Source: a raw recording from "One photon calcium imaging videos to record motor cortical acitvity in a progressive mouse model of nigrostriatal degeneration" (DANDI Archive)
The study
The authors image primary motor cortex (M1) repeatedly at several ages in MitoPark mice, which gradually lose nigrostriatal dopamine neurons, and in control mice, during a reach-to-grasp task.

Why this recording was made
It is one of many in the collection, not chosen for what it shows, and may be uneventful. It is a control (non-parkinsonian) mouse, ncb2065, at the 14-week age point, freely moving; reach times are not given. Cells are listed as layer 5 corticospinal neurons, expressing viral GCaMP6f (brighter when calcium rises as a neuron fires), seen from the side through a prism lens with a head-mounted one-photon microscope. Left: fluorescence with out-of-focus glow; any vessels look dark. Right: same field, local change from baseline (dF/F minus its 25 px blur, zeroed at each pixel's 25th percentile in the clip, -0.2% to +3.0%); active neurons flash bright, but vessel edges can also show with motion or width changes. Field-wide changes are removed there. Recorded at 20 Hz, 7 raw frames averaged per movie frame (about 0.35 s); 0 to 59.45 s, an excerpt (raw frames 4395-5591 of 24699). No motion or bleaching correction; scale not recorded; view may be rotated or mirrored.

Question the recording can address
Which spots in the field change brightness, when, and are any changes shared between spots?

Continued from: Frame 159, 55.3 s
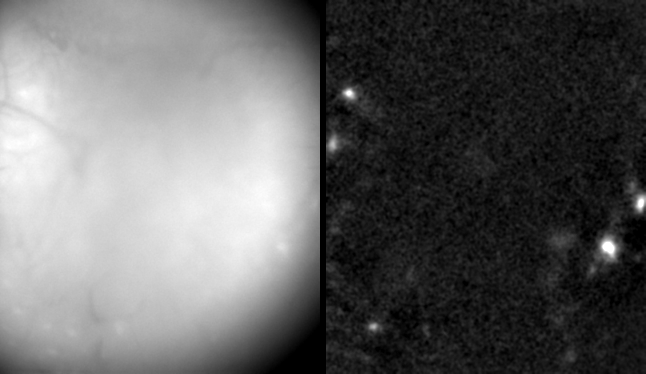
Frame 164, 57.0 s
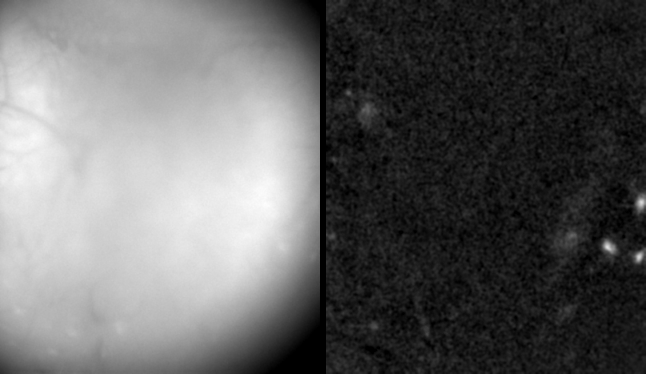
The corticospinal cells end their recent bouts on both sides of the field, while one neighbour at the edge starts firing again. The intense cell opposite the vessels holds its calcium to 55.6 s, then halves over the next second and keeps dimming through 57.0 s, slowly enough to suggest tapering spikes as well as clearance. The upper process is lost by about 56.0 s, while the cell itself is still bright. Thin dendrites clear calcium quickly for their volume, so this fits the dendrite reading, but weak signals also vanish first. The lower one shrinks to the compact spot at its far end, still faint at 56.3 s, which suits a separate neighbour better.

The upper edge source fades gradually, yet the lower one appears at 56.3 s and strengthens to 57.0 s, probably a renewed bout by the cell that fell silent before. A diagonal haze beside them, strongest near 56.3-56.7 s, probably comes from deeper cells or blurred dendrites.

On the vessel side, the edge source is gone by 56.0 s and the compact cell nearly so by 57.0 s. A hazy source beside that cell outlasts it, favouring a separate, deeper neighbour. Their overlapping declines allow a shared input to be ending, but do not prove it.

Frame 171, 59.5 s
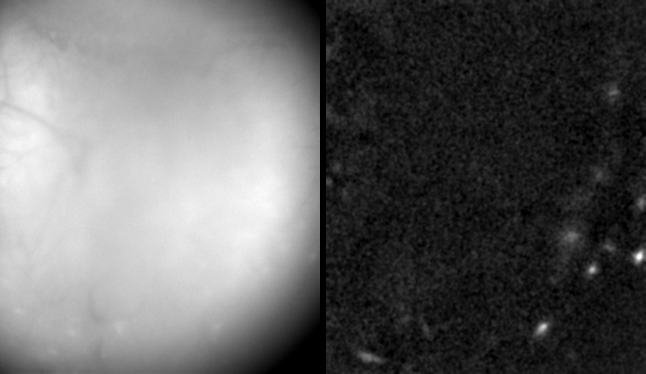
Corticospinal activity keeps passing between neighbours as the excerpt ends. The intense cell opposite the vessels sinks to a faint spot by 59.5 s, and the upper edge source also fades, but the lower edge source stays strong, so repeated spikes probably sustain its calcium. A hazy source farther up peaks near 57.7-58.1 s and declines as another rebounds below it, favouring several overlapping cells over one blurred dendrite in the diagonal haze.

A compact cell nearby, in the place of the neighbour that fired near 3.5 s, brightens between 58.1 and 58.8 s. One farther below appears at 59.1 s and strengthens, with a raw counterpart; it stands where a cell burst at 5.6 and 42.3 s, so the same cell is probably starting a third burst. On the vessel side, an edge source flashes at 57.4-58.1 s and has largely faded by 58.8 s, while an elongated source lower down fades and returns.

Over the minute, then, this control mouse shows selective, staggered bouts, with several cells firing repeatedly in changing company and occasional near-coincident onsets. Partly shared input is plausible, but its source and any link to reaching remain untested here.

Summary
Layer 5 corticospinal neurons carry motor cortex output to the spinal cord. Their spikes admit calcium, which brightens GCaMP6f until it is cleared. In this dopamine-intact mouse, small, changing subsets fired in bouts of about one to ten seconds while most of the field stayed quiet. Early sources opposite the vessels faded by 1.7 s. Separated cells brightened together at 5.6-5.9 s, and two held calcium high together at about 10.8-13.6 s, before activity passed to neighbours by 15.7 s. An elongated vessel-side source stayed strong at about 18-23 s and again at 28.7-33 s. Staggered chains ran through the cluster opposite at 24.5-27.3 s and 42.7-43.4 s. Two lower cells rose together at 46.9 s and dimmed by 48.3 s, as other bouts waned. One cell opposite the vessels peaked at 54.9-55.6 s, and its neighbours took over by 59.5 s. Several places fired repeatedly: that cell also at 1.4-2.8 and 32.9 s, one below it at 5.6, 42.3 and 59.1 s. Long bouts probably reflect repeated spikes replenishing calcium.

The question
Largely answered for which spots and when; only partly for sharing. Compact spots on both sides clearly brighten and fade at the times above. Measured sideways tissue shifts stay within about a third of a pixel, too small to produce the strong spots, including most on the vessel side; weak streaks and mottling at 23.8-24.5 and 38.1 s are motion. Shifts in depth were not measured. The clearest shared start is 5.6-5.9 s, when seven of 45 strong sources rise within 0.7 s. Even so, clustering of starts over the clip is not clearly beyond what independent cells with the same firing would give (p about 0.1-0.25), so shared input is plausible but unproven. The lower pair of 46.9 s is weak evidence: one member fired for five seconds from 26.6 s without the other. The local-change view removes field-wide changes, but raw fluorescence keeps them: the whole field swings together by up to about 2%, peaking near 9, 22, 29.4, 38 and 47 s. No reach times are given.

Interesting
1. Neighbours opposite the vessels often became active in turn (24.5-27.3 s, 57.7-59.5 s). This could mean partly shared input with different thresholds, or local inhibition: in mouse slices, premotor input excites corticospinal cells and recruits strong feedforward inhibition (PMC12889655). The staggering is fairly sure; its cause is not. Motion-corrected traces from the full recording, aligned to movement, would show whether the order repeats.

2. The field-wide raw swings are larger when more distinct spots are active (correlation about 0.35 after allowing for sideways shifts). Blurred deeper cells and dendrites may rise with the focused ones, but the swings also track tissue shifts, so focus or blood volume could contribute. Confidence is moderate in the link, low in its cause. A calcium-insensitive reference channel would separate these.

3. A faint process above the intense cell appeared by 54.9 s and vanished by about 56.0 s, while the cell kept most of its signal. It may be a dendrite clearing calcium faster than the cell body, but weak signal or overlap could mimic this; a second one, below, ends on a separately active neighbour. Confidence is low. Sparse labelling with two-photon imaging would settle it.

